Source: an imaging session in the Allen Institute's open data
# Deep in mouse visual cortex, the active cells change with the kind of scene

When the screen in front of this mouse switched from flashing spots to flashing photographs, one set of neurons half a millimetre down in its visual cortex fell quiet and another took over, each within about a second. A film of natural scenes brought in a third set and left the photograph cells mostly idle. Drifting stripes had their own cells, and a few cells fired in the grey pauses between the stripes. When a stimulus returned, as much as 44 minutes later, largely the same cells came back.

A second signal cut across these changes. When the eye flicked, one of two groups of cells reported which way it had gone, whatever was on the screen. All of this comes from one hour in one mouse. Results from other studies, and guesses about mechanism, are marked as such.

## The circuit and the experiment

The cells lay 434 to 514 micrometres below the surface of primary visual cortex, most likely in layer 5. That layer is a main output of the cortex. Its pyramidal neurons gather input from the layers above and send axons to other cortical areas, the striatum, the thalamus and the midbrain.

The mouse was an adult female from the Allen Institute's V1 Deep Dive project, bred so that excitatory neurons make the calcium indicator GCaMP6s. A two-photon microscope scanned six planes six times a second. Many cells appeared in more than one plane, and 623 outlines came down to about 347 neurons. Activity here means calcium fluorescence, a slow stand-in for firing. At this depth the signal is faint, so weak responses will have been missed.

The mouse was head-fixed, free to run, and had no task. It saw five kinds of stimulus in blocks of several minutes: drifting gratings that filled the screen, the same gratings in a 30-degree patch, scattered light and dark spots, photographs, and a two-minute film. Spots and photographs changed about three times a second. The photographs came once as a loop of 12 and once as a set of 118.

## Each kind of stimulus has its own cells

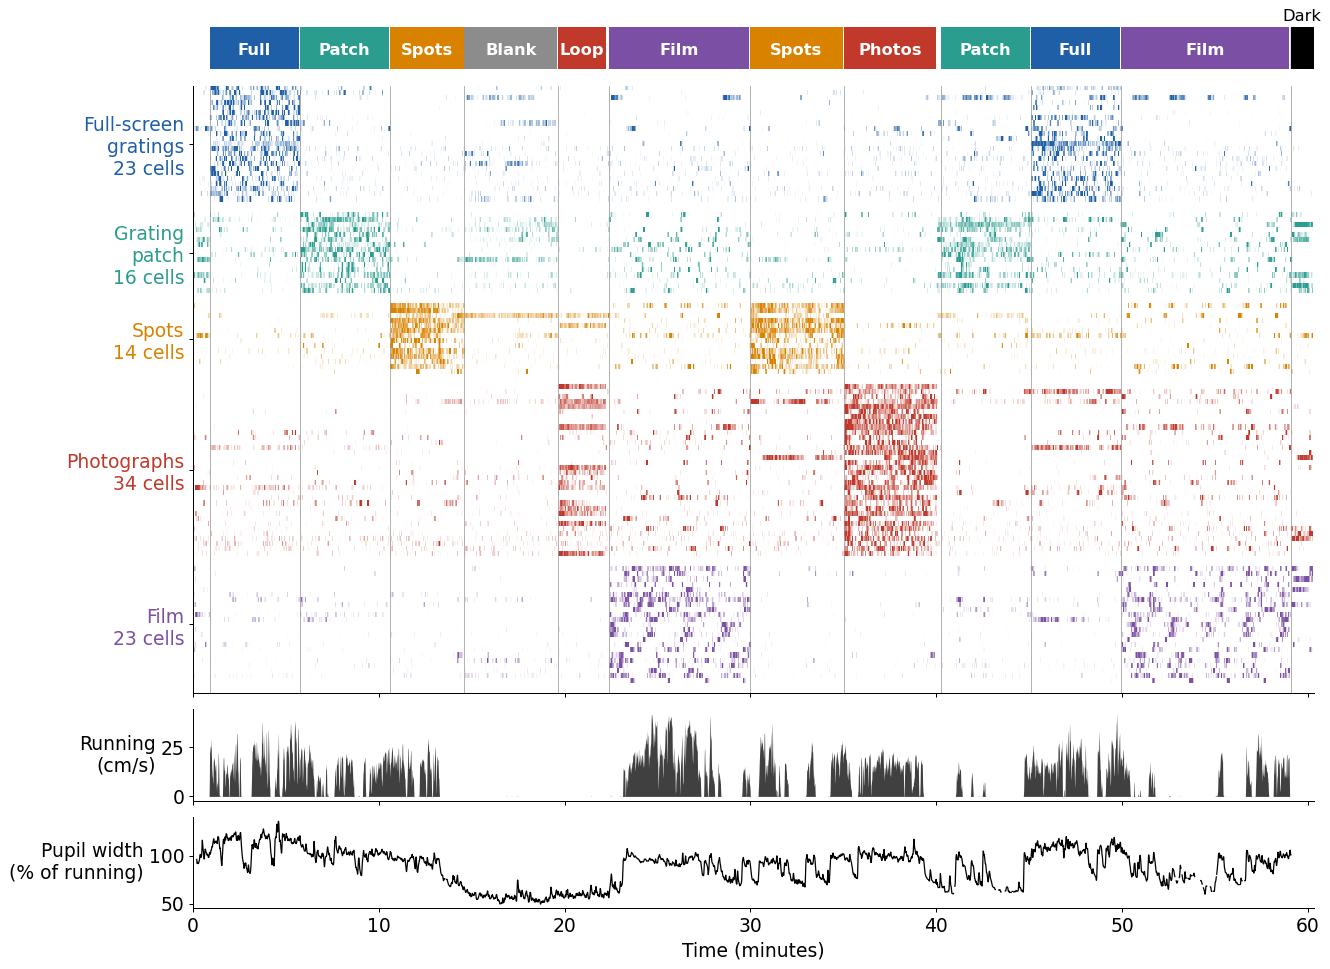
*Each row is a neuron, and stronger colour means more activity. Cells are grouped by the first showing of each stimulus and tested on the later one. For photographs, the two halves of the long block serve instead. "Loop" is the 12 repeating photographs.*

About a third of the cells, 110 of 347, clearly favoured one kind of stimulus. Photographs claimed 34, full-screen gratings 23, the film 23, the patch 16 and the spots 14. On the later showing, 100 of the 110 kept their favourite. The typical cell was about 3.7 times as active for it as for the other kinds, or 2.4 to 5 times depending on where its resting level is set. Half of the cells with the clearest signals belonged to a group, so a third is probably an underestimate.

The patch group was a mixture. Half of its cells were about as active on a plain grey screen, so they may favour the patch simply because it leaves most of the screen empty. Few cells in the other groups behaved this way.

Six seconds of population activity were enough to name the kind of stimulus in 257 of 258 later stretches. The information lay in which cells were active. Their average activity gave the right answer only 26% of the time, against a chance level of 20%. Running, pupil and eyelid together gave 33%. The patterns seen during running also identified all 123 later stretches in which the mouse stood still. The groups were intermingled, with no detectable separation in depth or across the cortex.

Spot cells and photograph cells were active for roughly half of their own blocks, whereas film and full-screen grating cells were active for under a fifth. Such persistence could suggest an internal state that labels the context, but the timing argues for direct visual drive. Both groups were halfway on within a second of their block starting and halfway off within a second of its end. They also cared about detail. Nine of the 14 spot cells had a receptive field, a place on the screen where spots excited them, out of only 20 such cells in the whole population. Of the 34 photograph cells, 27 told the photographs apart.

The sharpest surprise is the split between photographs and film, since both show natural scenes. The typical photograph cell was roughly six times as active during photographs as during the film (four to eight, again depending on the resting level). Its average during the film was no higher than during gratings. Film cells showed the reverse. The split was not absolute, as 15 photograph cells did respond to moments in the film. Indeed the film, which was also shown for longest, reached more cells than anything else: 219, or 63%, repeated their response from one showing to the next. In the most reliable cells an episode of activity lasted four to five seconds.

Other work has shown that stimulus category can be read from mouse visual cortex, and better from superficial than from deep cells (Esfahany and colleagues, 2018). Here even deep cells were nearly unambiguous. The groups need not be competing, however. A cell's activity rank in one kind of stimulus predicted its rank when that kind returned (correlations of 0.47 to 0.84), but said little about other kinds (median 0.05). Independent preferences combined with a high firing threshold would produce this picture. My guess is that photograph cells need abrupt changes of the whole image while film cells need sustained motion or structure. The photographs and film also differed in content, so that remains untested.

## Two groups report which way the eye moved

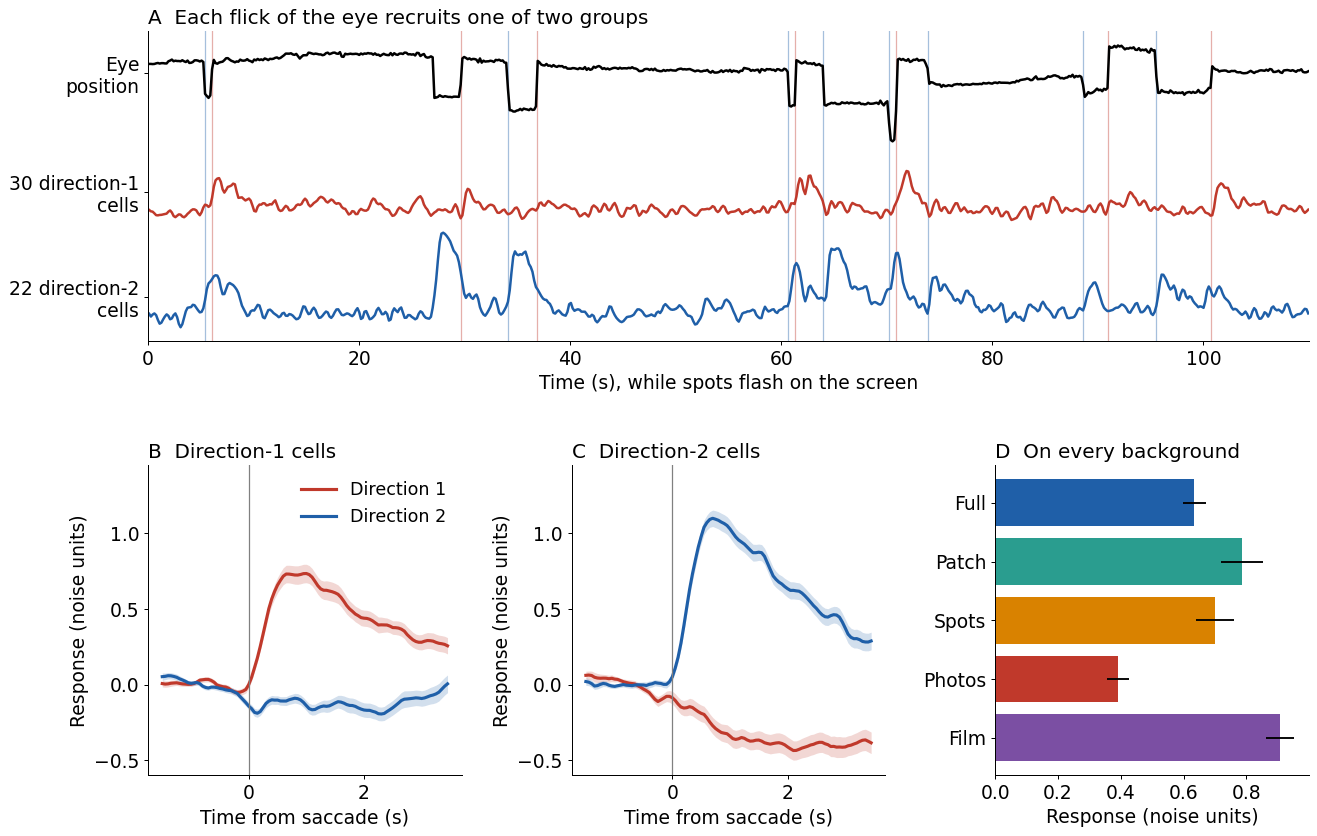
*A: eye position and the two groups' average activity; vertical lines mark the saccades that were detected. B, C: responses to isolated saccades. D: the response to the preferred direction during each stimulus. One noise unit is a cell's frame-to-frame measurement noise; bands and error bars are standard errors.*

The tracked eye made at least 346 saccades, quick jumps back and forth along one axis. They came about 11 times a minute during bouts of running, brief halts included, and only about once a minute at rest. They excited 78 cells, 22% of the population, and only six of those responded to both directions. Fifty-two cells had a firm preference, 30 for one direction and 22 for the other. Their response reached half its height in about 0.3 seconds and stayed above that for about two seconds. After the opposite saccade their activity dipped, partly because the response to the previous saccade was still fading.

This code carried over between scenes. Patterns taken from the other kinds of stimulus gave the direction of a single saccade with 94% accuracy, and with about 90% or better on each of the five backgrounds. They were right for 52 of the 55 saccades made while the screen was plain grey, mostly between gratings, when there was little image to slide over the retina. The response did vary in size. It was about half as large during the photographs, even when only running periods were compared.

Body movement is a serious rival, because saccades in one direction tended to coincide with a momentary halt in running. Yet halts without a saccade evoked at most about a fifth of the response. Direction was still read correctly for 27 of 28 saccades made while the mouse stood still, and with 91% accuracy during unbroken running. A jolt of the brain is an unlikely source for a two-second signal that was about four times larger in these cell bodies than in the surrounding mesh of fibres, although that mesh alone gave the direction 85% of the time.

Miura and Scanziani (2022) showed that the pulvinar, a nucleus of the thalamus, sends visual cortex a non-visual signal of saccade direction, which survives silencing of the retina. They also found that deeper cells told the two directions apart better. That input is the likeliest source here, and it could help the circuit distinguish its own eye movements from motion in the world. This session cannot prove a non-visual origin, because the edges of the screen stayed visible and the imaging was too slow to tell whether the cells led the eye.

## Large gratings recruit many cells and silence a few

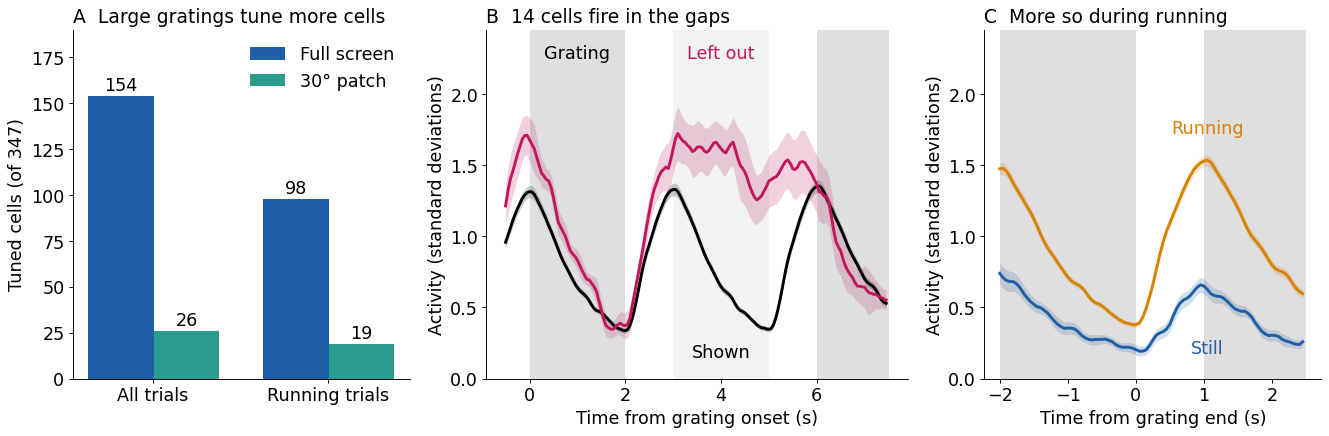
*A: cells tuned to the direction or stripe width of gratings; the running comparison uses fewer trials, equal in number for both sizes. B: gap cells when the next grating was shown (black) or left out (pink, eight trials). C: the same cells during running and stillness. Shading marks gratings.*

Many neurons in visual cortex respond less when a grating extends beyond their receptive field, an effect called surround suppression. This population mostly favoured the larger stimulus. Full-screen gratings revealed tuning in 154 cells (44%), and the patch in only 26 (7%). Of the cells tuned to either, 82% responded more to the full screen. Only 11 of the 26 patch-tuned cells preferred the patch.

Running is known to weaken surround suppression (Ayaz and colleagues, 2013), and the mouse ran less during the patches. But equal numbers of running trials still gave about 98 tuned cells against 19. Nor did the patch simply miss this piece of cortex, since it drove the surrounding fibres about 80% as strongly as the full screen did. These neurons may need input pooled over a wide area to reach threshold. Scattered receptive fields and a moving eye will have put some of them outside the patch, so the size of the advantage is less certain than its direction.

A small set of cells did the opposite of the rest, falling during each grating and rising in the one-second gap after it. Thirty-five cells showed this pattern. In 14 of them, 4% of the population, it was plain even before background fluorescence was removed. These gap cells were halfway up 0.4 seconds after a grating ended, and 13 of the 14 did so after all twelve directions of drift.

Trials in which the grating was left out show what they signal. A brief response to the end of a stimulus would have faded. Instead the group stayed active through four seconds of grey, until the next grating shut it down. Nine of the 14 were also active on the grey screen before any stimulus had appeared. The other five were nearly silent then, and may need a preceding pattern to rebound from. Running enlarged the gap response in all 14 cells, typically 2.3-fold. Not every pattern silenced them. The film held nearly all of them down, but about half were active during the spots or the photographs.

Cells suppressed by contrast have long been known as a small minority in the visual system, and in mouse cortex many are inhibitory VIP interneurons (Millman and colleagues, 2020). Here the behaviour appears in a mouse line that labels excitatory cells. A plausible mechanism is a steady drive that grows with running, held down by inhibition that large moving patterns recruit whatever their direction. Such cells might tell their targets that the animal is moving while little moves across its view.

## Running changes the strength of the response

The mouse ran for 48% of the time, typically at 17 centimetres per second. Running raised responses to preferred gratings and preferred film moments about 1.5-fold. Within each of the five stimulus groups, the typical cell was 1.3 to 1.5 times as active, a modest change beside the several-fold effect of the stimulus itself. Not every cell gained: 112 rose with running and 56 fell. Those counts depend on how much background glow is discounted, but 13 cells fell even with none removed.

Arousal without running had its own effect. While the mouse stood still, 65 cells rose with pupil size and 11 fell. A cell's link to the pupil only weakly predicted its link to running (correlation about 0.1 to 0.3, depending on the periods compared). The two may reach this circuit by partly separate routes, but the pupil link was itself noisy, repeating between parts of the session with a correlation of 0.4 against 0.8 for running.

From about minute 13 to minute 23 the mouse appears to have become drowsy. It did not run, it made almost no saccades, the pupil shrank to 58% of its running width, and the eyelid opening narrowed by a quarter. The blank screen shown during part of this time seems to have been brighter than the usual grey, but the pupil stayed small after it ended. Vision still got through. The loop of photographs fell within this spell and recruited 18 of the 34 photograph cells, which were otherwise identified a quarter of an hour later in an alert, mostly running animal.

## Responses fade over a minute, and some cells start late in the dark

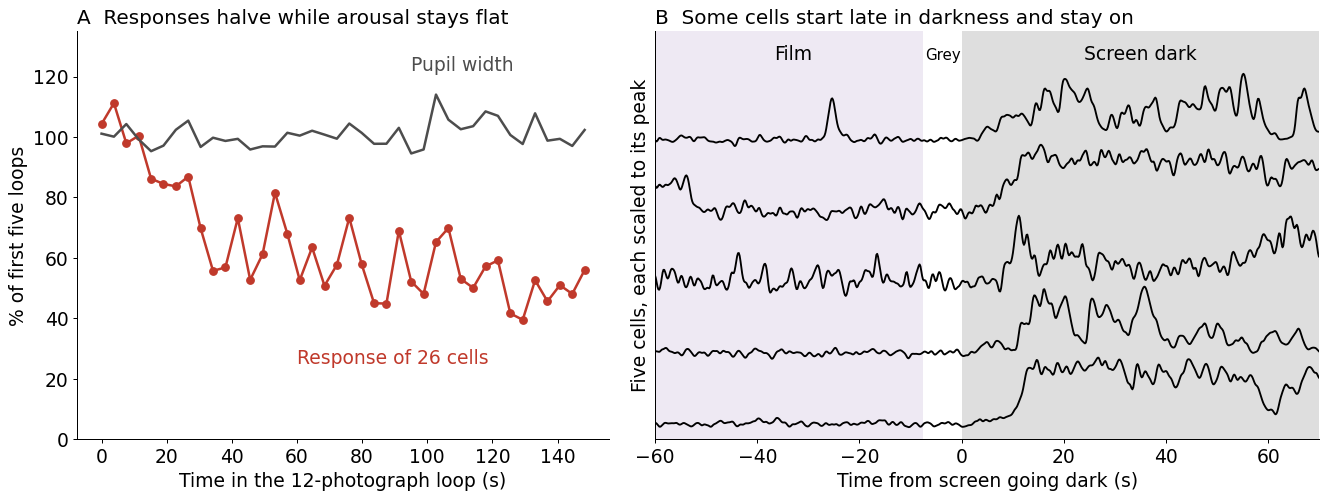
*A: the average response on each of 40 passes through the same 12 photographs, with pupil width. B: five late-starting cells at the end of the session.*

The drowsy spell allowed a look at adaptation while behaviour hardly changed. As the 12 photographs repeated every 3.8 seconds, the 26 cells they drove lost about half their response, with a time constant of about 30 seconds. Twenty-two of the 26 declined. Pupil width changed by only about 2% from the first loops to the last.

With 118 photographs, each returning on average every 37 seconds, the photograph cells lost about a quarter of their activity, mostly as an opening burst ended, and then held steady over five minutes. Inputs carrying particular images may weaken when used often. But spot cells lost 35 to 40% in their first two and a half minutes, during which no pattern of spots was repeated. The loop also differed in arousal and came straight after the bright blank screen. The fading could therefore be a general adjustment to continued stimulation, in the cortex or earlier in the visual pathway.

The immediately preceding stimulus mattered less. A preferred grating did not weaken the response to another one a second later. That response was slightly larger, as lingering calcium would predict. Responses to a photograph depended a little on which picture came before, but the slow indicator could explain this too.

The last surprise came in the final 70 seconds, when the screen went dark, judging by a drop in stray light and a sudden widening of the pupil. Seventeen cells became clearly more active than in any 50-second stretch of the stimulus programme. Other stretches of that length set such a record in about one cell, and never in more than six. Several of the 17 were already active on the preceding grey screen. Five others waited 7 to 11 seconds, then climbed and stayed active for most of a minute. One reached more than 20 times its best level during the programme. That cell did not need darkness, however. On the grey screen before the first stimulus, it had reached two-thirds of its dark level for about ten seconds.

The delay is far too long for an ordinary response to light going off. It might reflect a slow release from cortical inhibition once the screen is empty, or the retina adapting to darkness. The long dark spell happened once, after the running record had ended, so a change in behaviour cannot be excluded. It does show that a deep cell can be nearly silent through an hour of standard stimuli and still be capable of strong, sustained activity.

